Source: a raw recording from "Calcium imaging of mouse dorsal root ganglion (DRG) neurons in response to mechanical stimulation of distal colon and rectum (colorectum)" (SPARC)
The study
Colorectum, spinal nerves and DRGs (T12 to S1) are removed together and kept in warm Krebs solution. The colorectum is stimulated mechanically (distension, mucosal shear), then chemically, while one ganglion is imaged, to ask which neurons respond and in which ganglia they lie.

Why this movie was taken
It is one of many recordings in a survey of ganglia and stimuli. It shows the L1 ganglion of mouse 20200923 (saline group), still connected to the colorectum; by its file name, the stimulus is graded distension, in steps from 15 to 60 mmHg. VGLUT2 sensory neurons express GCaMP6f (brighter when calcium rises); widefield. Only a small share of a ganglion's neurons serve the colon. Left: fluorescence, reduced in size. Right: the same field aligned, each spot's rise over its baseline relative to its surroundings (black none, white 6%), lightly smoothed. It hides field-wide changes; focus shifts, movement, debris or dust can light it up. The 175 frames are one in 7 of 1225, so brief events can be missed. Stimulus onsets, frame times and scale are not recorded.

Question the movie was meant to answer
Do any neurons in this ganglion change their calcium signal during colorectal distension, and if so, which, where and when?

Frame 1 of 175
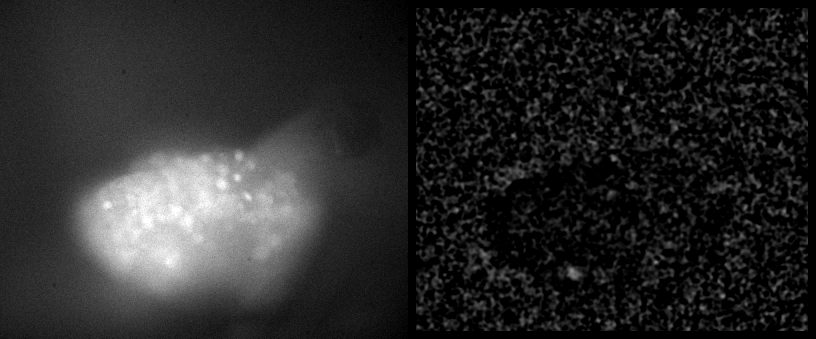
The L1 ganglion holds the cell bodies of sensory neurons, each of which sends one axon branch to peripheral tissue and another to the spinal cord. Only a minority should innervate the colorectum, probably reaching it through the lumbar splanchnic nerves. From other work, stretching the gut wall opens mechanosensitive channels in the afferent endings. The resulting spikes travel along the axon and can invade the soma, where voltage-gated calcium channels open and GCaMP6f brightens. Graded distension therefore tests which VGLUT2 neurons respond, and whether they do so at mild pressures or only at those approaching the noxious range.

The ganglion now appears largely quiet. Its packed somata glow above a diffuse haze from out-of-focus cells, and the tissue tapers at one end, probably into a root or nerve. The brightest somata need not be active, since resting fluorescence also depends on GCaMP expression, resting calcium and depth. The rise over baseline is mostly noise, except for one weak, roughly soma-sized patch near the margin away from the taper, close to a bright cell. This could be a neuron with slightly raised calcium, perhaps firing spontaneously, or a small focus or alignment difference; a single frame cannot tell, nor link it to distension.

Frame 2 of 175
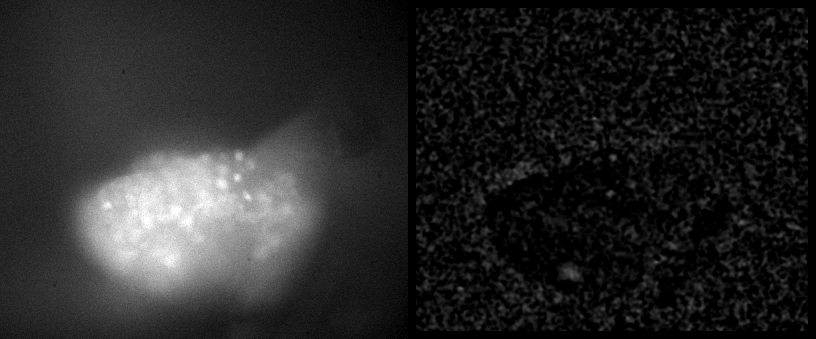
No neuron begins a clear calcium response over this interval, and the L1 ganglion stays largely quiet. The weak patch near the margin away from the taper persists, so random noise is an unlikely explanation, but it is now fainter and more spread out, without the compact outline of a soma.

Falling calcium in one neuron could explain this: after firing stops, pumps and exchangers clear calcium and GCaMP6f dims. A deeper, out-of-focus cell would also look diffuse. A faint band along the ganglion's opposite edge appears in both frames, mostly just outside the packed somata, which suggests that the tissue sits slightly off its baseline position or focus. That offset could light up the patch, but the ganglion neither moves nor loses sharpness between these two frames, so a new shift does not explain its dimming. Nothing yet ties it to colorectal distension; a renewed, soma-shaped rise at the same place would favour a neuron.

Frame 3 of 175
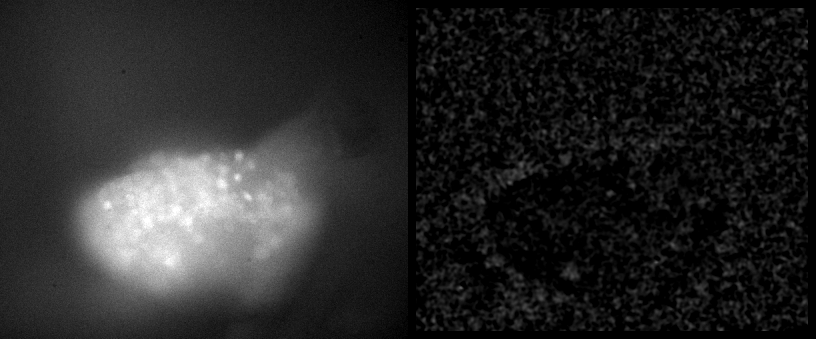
The ganglion's neurons stay quiet over this interval, and none shows a soma-shaped calcium rise that could be called a response to distension. The weak patch near the margin away from the taper fades again in the smoothed map, but in the fluorescence itself almost all of its fall came between the first two frames, and it now holds at roughly 1 to 2% above its surroundings. A brief calcium transient that ended early could leave such a drop, with pumps and exchangers lowering calcium while GCaMP6f releases it, but the remaining level is steadier than a decay should be. The tissue has not moved measurably, so settling back toward its baseline position does not explain the fading either.

A second faint, diffuse patch now shows farther along the same side, at the ganglion's rounded end. It lies on the blurred rim rather than over a distinct cell body, and the band along the opposite edge persists, so slight movement or focus change is the likelier cause. It is barely above the background flicker, and would have to strengthen in place to suggest a deeper active neuron.

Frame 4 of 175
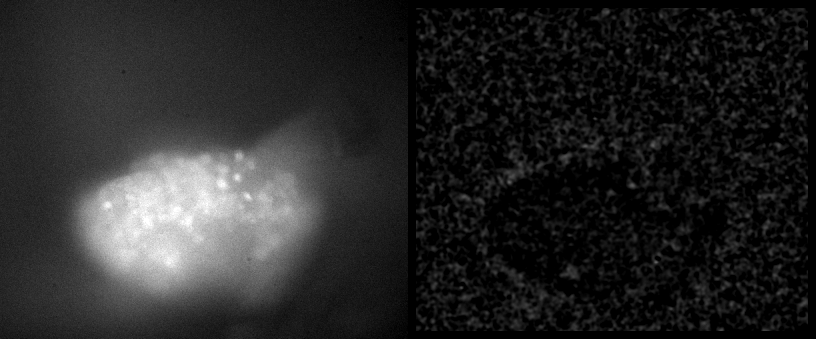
The neurons of the L1 ganglion remain quiet, and no soma shows a calcium rise that stands out as a response to distension. The faint patch at the rounded end has broken up into background flicker instead of strengthening, so it gives no support for a deeper active neuron there.

The patch near the margin away from the taper has stopped fading and holds about the same weak, ragged outline. A plateau fits a single neuron clearing calcium after a burst less well, though low-rate firing could sustain one. The band along the opposite edge also persists, so a small lasting offset in position or focus probably explains both. A tiny new speck beside the bright somata near the taper is smaller than a cell body and fits slight movement of a bright cell's edge. The quiet could mean that distension has not begun, or that the neurons in view do not respond to it.

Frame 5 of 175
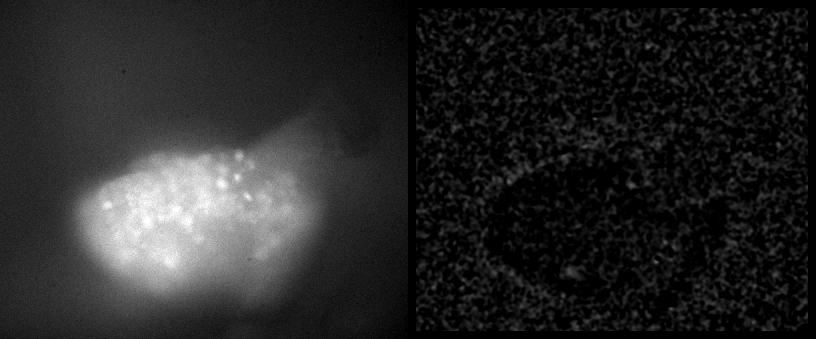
The L1 neurons stay quiet, with no soma brightening enough to suggest that distension has driven spikes into it. The patch near the margin away from the taper persists at similar strength, and its outline is still ragged and shifting. It neither decays as a single calcium transient should nor rises afresh. Steady low-rate firing in a deeper neuron remains possible, but the band along the opposite edge persists with it, which still favours a small offset in focus or position.

The tiny speck beside the bright somata near the taper has also lasted, so it is not random flicker, though it remains smaller than a cell body. The bright somata themselves look unchanged. Without a recorded stimulus onset, this quiet cannot separate a period before distension from pressure too low to recruit these afferents, or from neurons that serve other targets. It does provide a stable reference for judging later rises.

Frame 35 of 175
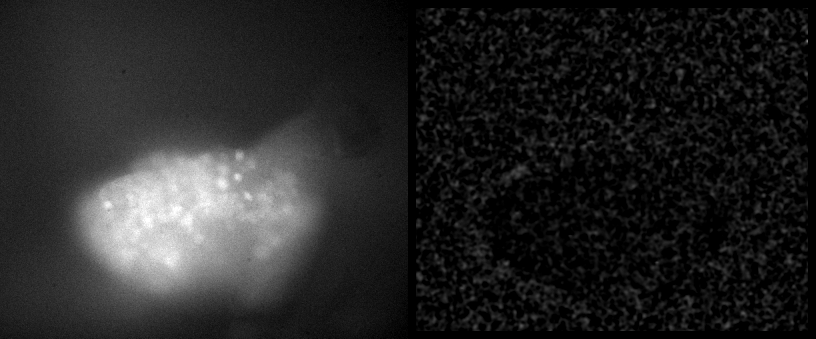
The L1 neurons are quiet again at this frame, but the ganglion has been pulled out of place and partly let back in the meantime. Relative to fixed dust marks it shifted at about frames 9 to 10, by roughly a twentieth of a soma's width, held there, and moved partway back at about frames 32 to 33. If the whole recording lasts 30 to 35 s, that hold is 4 to 5 s, close to the 5 s pressure steps used in earlier work with such a preparation (PMC6513768). The colorectum was therefore probably distended by its first and mildest step, tugging on the attached nerves. No soma brightened distinctly during the hold, so this step evoked no response detectable in the neurons in focus.

The patch near the margin away from the taper held until the shift and disappeared as it began, and it has not returned. The coincidence favours position or focus, although the incomplete return leaves a brief spell of spontaneous firing possible. The edge band has shrunk to an uneven smear on the rim without the form of a cell body. The brightest somata keep their glow, which suggests high GCaMP expression or good focus more than activity.

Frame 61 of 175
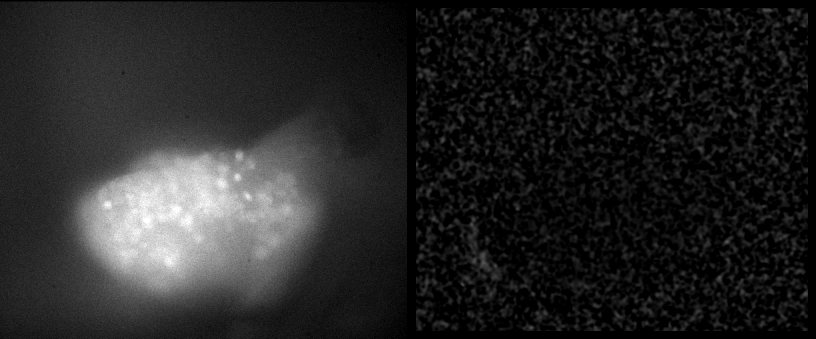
The colorectum is probably being distended a second time, yet no L1 neuron shows a clear response. Relative to the dust the ganglion shifted again at about frame 40, in the same direction as before and farther, though still by less than a tenth of a soma's width, and it remains displaced now. The larger shift fits a higher pressure step pulling harder on the attached nerves. The brightest somata keep their resting glow. One blurred soma on the taper side averages 1 to 2% brighter while the tissue is displaced, which is too weak in single frames to call a response.

A narrow arc along the rounded end, on the blurred margin beyond the packed cell bodies, comes and goes about every 3.8 frames. A rhythmically firing neuron should show a compact soma, whereas the arc follows the ganglion's contour, so its edge is probably rocking slightly. The same rhythm was already present on this rim before the first shift, so distension did not start it. With no heartbeat or breathing in this isolated preparation, flowing Krebs solution or contractions of the attached colorectum could drive it; the frames cannot say which.

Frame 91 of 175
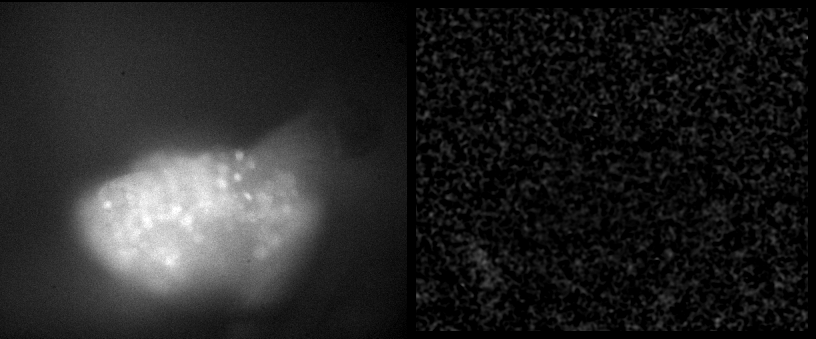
The colorectum is probably in its third distension step, and a few L1 somata change slightly in time with it. The ganglion returned near its starting place at about frame 65, then jumped again within a single frame at about 73, by roughly an eighth of a soma's width, and is still held there. From that same moment a compact spot over a blurred soma on the taper side, opposite the brightest cells there, has stayed about 2 to 3% brighter than its surroundings. It flickers from frame to frame but persists, so it is not noise.

Spikes admitting calcium could produce this, but focus is a serious rival. Somata along the opposite margin have dimmed by 1 to 2% over the same frames, as expected if the pull tilts the ganglion, bringing one side nearer focus and carrying the other away. A distension response would not explain cells dimming in step with it. The arc on the rounded margin keeps its rhythm, now with a somewhat wider swing. The bright somata near the taper and the lone cell toward the rounded end keep their resting glow.

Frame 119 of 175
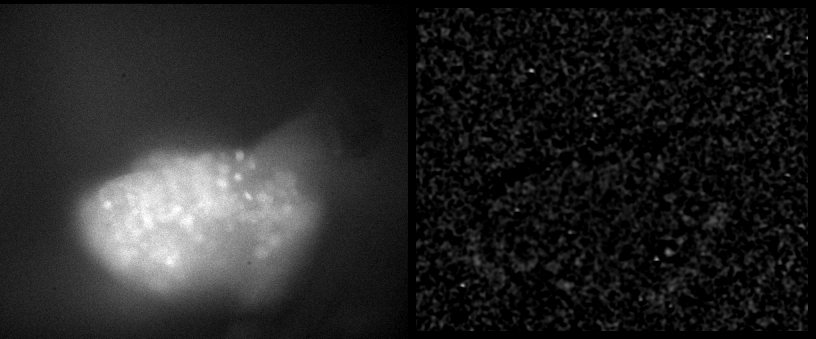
The L1 ganglion is displaced more strongly than before, probably by the fourth and highest distension step, and the taper-side soma brightens with it. The tissue returned at about frames 97 to 99 and the spot faded with it. At frames 105 to 106 the ganglion jumped again, by about a quarter of a soma's width, and the spot rose in the same frames to between 4 and 5% above its surroundings. It is round, soma-sized and lies over a visible cell body, as expected if spikes had opened voltage-gated calcium channels.

The rest of the ganglion argues for movement. Sharp specks appeared at dust marks, some outside the tissue, in the same frames. A bright soma near the margin away from the taper also rose, by about 2%, and a broad diffuse patch brightened at the margin on the taper side, while several somata along the opposite margin fell by 2 to 3%. One side gaining and the other losing fits a ganglion tilted through the focal plane. The spot's size at each step follows how far the tissue has moved. A pressure-graded neuron could do the same, so a small response hidden under the focus change cannot be excluded.

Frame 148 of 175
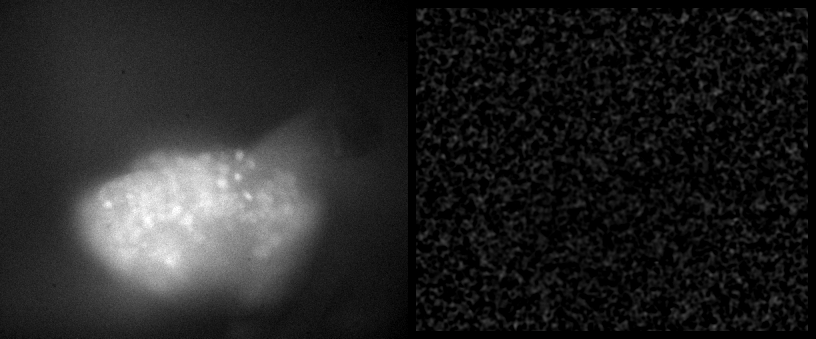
No L1 neuron now holds raised calcium, and the ganglion has been released. At about frames 130 to 132 it swung most of the way back, then crept to its resting place by about frame 145, as expected if the colorectum was emptied at the end of the highest pressure step and the nerves slackened. The taper-side spot, steady at about 5% until then, collapsed within the same two or three frames, together with the specks at the dust marks and the diffuse patch at the margin on the taper side. The somata on the opposite margin that had dimmed recovered at the same time. A neuron that stopped firing would dim as pumps and exchangers cleared its calcium, but no tail outlasting the movement stands out, and dust cannot respond to the colorectum. Focus and position are therefore the likelier cause of the spot.

Near the rounded end, a faint broad patch inside the rim beside a strip that falls below its surroundings keeps appearing and fading every few frames. This paired rise and fall along the edge is the same slight rocking continuing after release, and fits movement better than firing. The bright somata keep their resting glow.

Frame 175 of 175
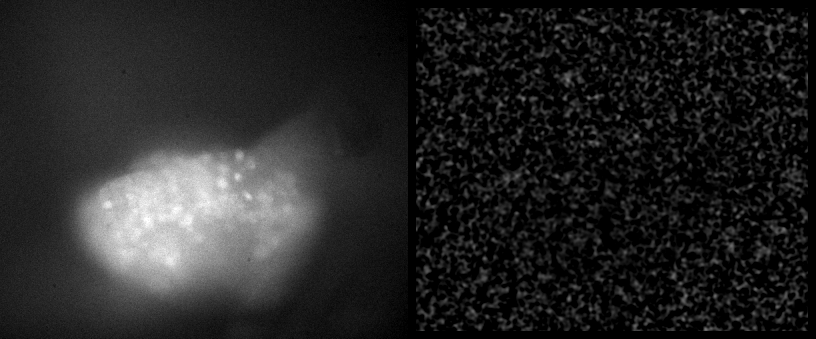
The L1 neurons end the recording quiet, with no soma holding calcium above its baseline. The ganglion lies close to its resting place and makes no further step-like shift, so the distension series has probably ended. No neuron fires late enough to show an after-response. The strip near the rounded end still dips every few frames, so the rocking of the margin outlasts distension and swings about as far as between the earlier steps. The last frame's stronger flicker extends well outside the tissue, so it is not neuronal activity.

Across the recording, no neuron gives a convincing distension response. The taper-side spot grew with each larger shift of the ganglion and vanished at each release, while somata on the opposite margin did the reverse, so tilt through the focal plane probably explains most of it. Distension may have excited few or no VGLUT2 neurons in the focal plane, since most L1 neurons probably serve other targets. Small responses locked to the movement, brief transients, deeper cells, or too few spikes reaching the soma could also hide responses, so this does not show that L1 lacks colorectal afferents.

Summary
The L1 ganglion packs together sensory neuron somata, a minority of which probably serve the colorectum. From other work, distension opens mechanosensitive channels in their endings, and spikes can invade the soma, admit calcium and brighten GCaMP6f. The stimulus left a mechanical trace here: relative to fixed dust, the ganglion shifted and held four times, at about frames 9 to 32, 40 to 65, 73 to 97 and 105 to 131, each time farther, up to about a quarter of a soma's width. Four steps of about 5 s match the 15, 30, 45 and 60 mmHg protocol of earlier work (PMC6513768), and a T13 ganglion given the same stimulus shifts at nearly the same frames. One soma-like spot on the taper side brightened in time with the shifts, averaging about 1.4, 2.5 and 4.7% in the last three, and fell with each release. Somata on the opposite margin dimmed at the same moments and dust specks appeared, so the pull probably tilted the ganglion through focus. A weak patch near the margin away from the taper vanished as the first shift began. The rounded rim rocked throughout, about every 3.8 displayed frames. Total fluorescence fell slowly, by about 7%, probably bleaching, without a visible rise at any step.

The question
Probably not, for the neurons in focus. Distension times can be inferred from the movement, so the neurons were probably watched through all four steps, yet none shows a rise separable from it. The taper-side soma is the only candidate. Its brightness follows displacement closely, and in a companion recording of the same ganglion at another depth, probably the same cell lies in sharp focus and does not brighten at any step, although the ganglion shifts similarly. By contrast, an L6 ganglion in this dataset has somata whose rises outlast or cross the shifts. After movement was accounted for, no soma-sized change above about 1% remained here. Small responses locked to the movement, brief transients and deeper cells could still be missed. This does not show that L1 lacks colorectal afferents: removing T13 to L1 ganglia weakens the pain reflex to distal colonic distension from 40 mmHg upward (PMC9475039).

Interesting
1. The ganglion's shift could serve as a built-in record of distension, growing with each step. I am fairly sure of the timing, but the assignment of pressures is inferred. Matching it to valve or pressure records would test this.

2. The rim's rhythm runs before, between and after the steps, and swings somewhat wider in the third and fourth. Distension therefore does not cause it, though tension on the nerves may enlarge it. Its true period could be aliased by the one-in-seven sampling. Stopping the perfusion and paralysing the gut muscle would separate the sources.

3. The taper-side spot could still hide a weakly active colonic afferent. Confidence is low. Imaging several depths at once, tugging the nerve without distension, and retrograde tracing from the colorectum would test this. The same caution applies to the few very bright somata near the taper: in the companion recording at another depth different cells stand out, so focus contributes to brightness as well as GCaMP expression or resting calcium.

